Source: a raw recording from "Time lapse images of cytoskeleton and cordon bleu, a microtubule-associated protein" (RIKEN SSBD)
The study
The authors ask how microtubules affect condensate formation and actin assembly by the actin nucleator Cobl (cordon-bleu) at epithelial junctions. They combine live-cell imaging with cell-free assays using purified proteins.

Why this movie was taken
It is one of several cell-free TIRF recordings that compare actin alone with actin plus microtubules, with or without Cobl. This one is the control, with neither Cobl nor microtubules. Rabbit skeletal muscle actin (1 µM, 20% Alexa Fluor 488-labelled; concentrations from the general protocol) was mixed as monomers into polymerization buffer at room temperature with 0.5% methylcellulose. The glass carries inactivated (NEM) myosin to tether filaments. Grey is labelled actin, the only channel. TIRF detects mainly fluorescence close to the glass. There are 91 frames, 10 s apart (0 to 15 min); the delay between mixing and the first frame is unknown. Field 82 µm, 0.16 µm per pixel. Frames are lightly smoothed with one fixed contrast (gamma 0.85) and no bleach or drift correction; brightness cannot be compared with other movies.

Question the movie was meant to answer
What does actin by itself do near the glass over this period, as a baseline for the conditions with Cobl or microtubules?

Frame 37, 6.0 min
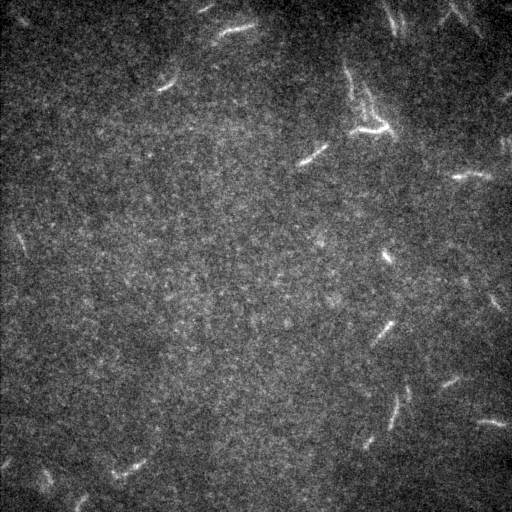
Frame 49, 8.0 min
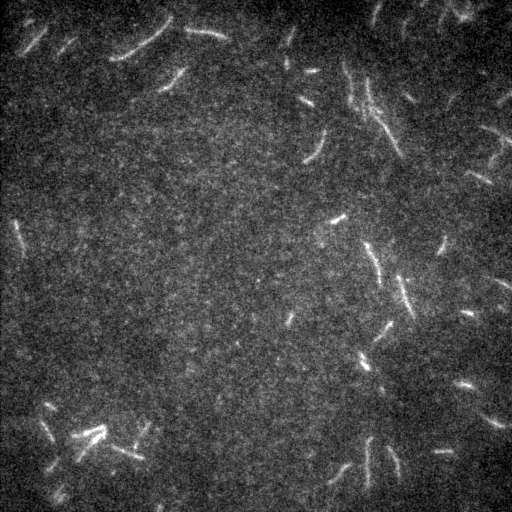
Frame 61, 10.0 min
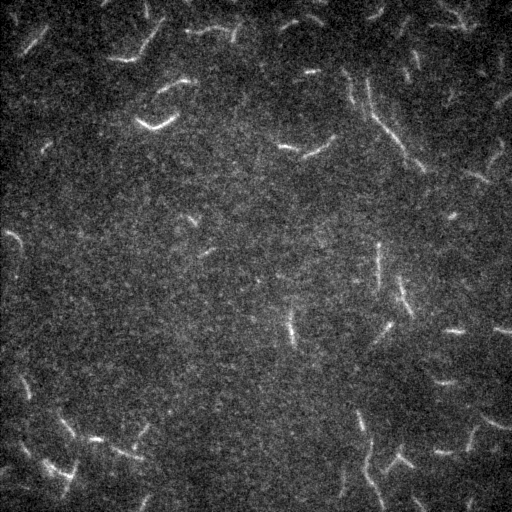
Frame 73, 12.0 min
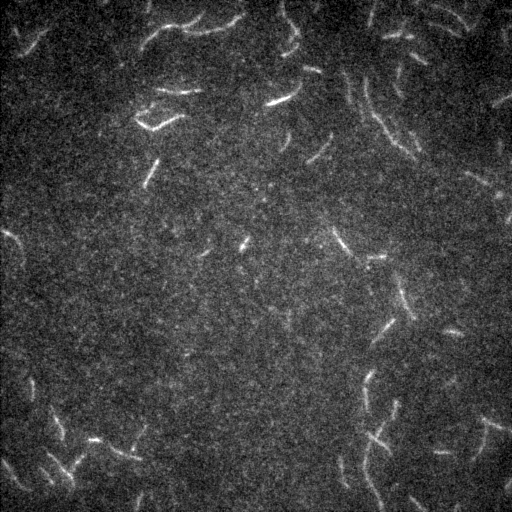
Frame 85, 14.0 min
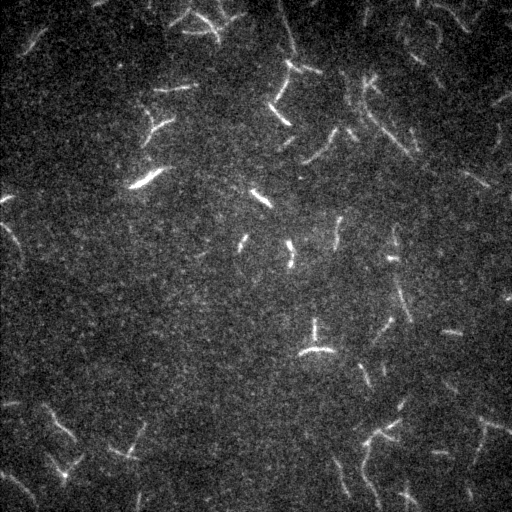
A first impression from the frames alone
Elongation stops while filament delivery to the glass continues. Seen: held filaments gained roughly 0.6 µm per minute at 4-7 min, then kept nearly constant length to 15 min. Bright newcomers also barely lengthen. Known: 1 µM actin should add about 1.5 µm per minute until monomer nears about 0.1 µM. Inference: monomer is low, ends are blocked or photodamaged, or assembly in solution used up the pool unseen. Because newcomers stall too, damage accumulated at the glass is not enough on its own. The notes report that the other controls still elongated at 15 min, so something may differ in this chamber.

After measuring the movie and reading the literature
Held actin filaments barely lengthen after eight minutes
In one chamber of pure actin, most filaments held on the glass keep nearly the same length from about 8 to 15 minutes, but two of four other chambers show the same near-stall and the cause was not tested.

The tests that would settle the cause, measuring free monomer, adding fresh monomer, or imaging an unexposed field, cannot be run on these movies. What follows separates what is seen from what is guessed.

Seen: actin filaments held on the glass in this control barely lengthen late in the recording. Across 24 filaments the median rate is 0.04 µm/min (CI -0.10 to 0.14), with about 3 of 24 above 0.25. In hand-placed kymographs 8 of 11 stay within ±0.11 µm/min; three noisy ones do not. The same measurement reads artificial filaments growing at 0.3 or 0.6 correctly, but is at its limit at 0.1 and was not tested above 0.6. Published constants give about 1.6 µm/min at 1 µM (calculated).

Less secure: that growth was faster before and then stopped. The early rate is 0.25 (0.10 to 0.32) from five filaments, its interval overlapping the late one; the reader's 0.6 is not confirmed beyond individual filaments (one track). An earlier, noisier tracking gave 0.36 µm/min (n=9, interval including zero) at frames 61-72, against the stall.

Not special to this chamber: held filaments are equally slow in control 2 (n=9) and in one Cobl plus microtubule chamber (n=11). They grow slowly in control 1 (0.21, n=32) and one microtubule chamber (0.18, n=35). So two of four opened chambers repeat the near-stall, and the claim that other controls still elongate holds for one of two.

Possibly special: mobile or newly landed filaments stay near 3 µm from frame 26 here, while their length rises in the four others. But this class re-counts pivoting filaments, strict landings are few, and controls 1 and 2 are almost flat in their last six minutes. Total filament length at the glass slows here and rises in both controls. Delivery continues, at 3.7 falling to 2.0 per minute, with small counts.

Untested cause: low competent actin or early approach to steady state is my leading guess (0.4). Arrest at the glass by tether or light, and length-selective landing, are each about 0.25. I therefore withdraw the stronger statement that solution filaments stopped growing. The reader's argument that stalled newcomers exclude glass-side damage as sufficient is not established, because newcomers were followed only briefly and length-selective landing remains open.

Nearest opened paper: PMC4375888, which describes pauses of tethered filaments and light effects. Little is left as new. The source paper could not be read. This is a useful caution about slow elongation in this assay, of low general interest.

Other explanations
(1) Local arrest at the glass by NEM-myosin contacts or photodamage, about 0.25. For: held filaments also near zero in ctrl2 and Cobl+MT1 while their mobile/new class lengthens; long-held filaments lose 17-45% of brightness, so they receive damaging light; tether-dependent pauses are published. Against: mobile/new lengths are constant too, but re-counting weakens this.
(2) Length-selective landing or capture, about 0.25. For: the class approaches 3-4 µm in all five chambers, with ctrl1 and ctrl2 nearly flat late, and Cobl+MT1 strict landings fall 2.80, 2.58, 2.28. Against: slopes from frame 26 are positive in the other four. It explains arrivals, not held filaments, so it would have to act with rival 1.
(3) Optical or analysis effect as the main cause, about 0.1: bleached ends, ends out of the TIRF layer, rejection of fast growers. For: F2's dim tail drops below threshold. Against: sharp edges, correct readings of simulated bleaching filaments, constant bright newcomers F9 and F10 (only 1.5-2.5 min).

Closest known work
PMC4375888 (Crevenna et al. 2015 eLife; opened in passages) is nearest. Same: single actin filaments on NEM-myosin in TIRF; pauses at ends; says earlier TIRF work (Kuhn & Pollard 2005, Fujiwara 2007) saw pauses and called them artefacts; discusses light-induced dimerization (Niedermayer 2012). Differs: barbed ends on NEM-myosin elongated normally (11 per µM per s) with occasional pauses. Left over here: near-zero growth of most held filaments in three of five chambers, which may be preparation quality. PMC10216264 (opened in passages): normal elongation about 36 nm/s; passages read cover PEG, BSA and sucrose, not methylcellulose. Kuhn & Pollard, Fujiwara and Niedermayer were not opened.

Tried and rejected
Skeleton tracking set aside as noisy (tracks fragment on contact or rotation); its frames 61-72 value (0.36, n=9) goes against a stall and is reported above. Strict landing lengths too few in main and mixed with surface spots in ctrl2. Background as a monomer gauge rejected: bleaching. Cobl+MT1 late total length unusable (crowding breaks segmentation; -98 µm/min). Main against other chambers, held rates, uncorrected, one chamber each: ctrl1 p=0.004, MT1 p=0.06, ctrl2 p=0.60, Cobl+MT1 p=0.72. Synthetic non-growing dim filaments exceeded 0.25 in up to 17%, so main's 3 of 24 may be noise.
Raw data: light smoothing and fixed contrast apply; no projection in time was used for lengths. The kymograph takes the brightest pixel across a 9- or 11-pixel band, which can pick up a neighbour (F8, F9 touch each other) but was run the same way on synthetic filaments. Frame-to-frame differences are steady, so no sign of repeated or spliced frames; few pixels saturate (27-280 per sampled frame).

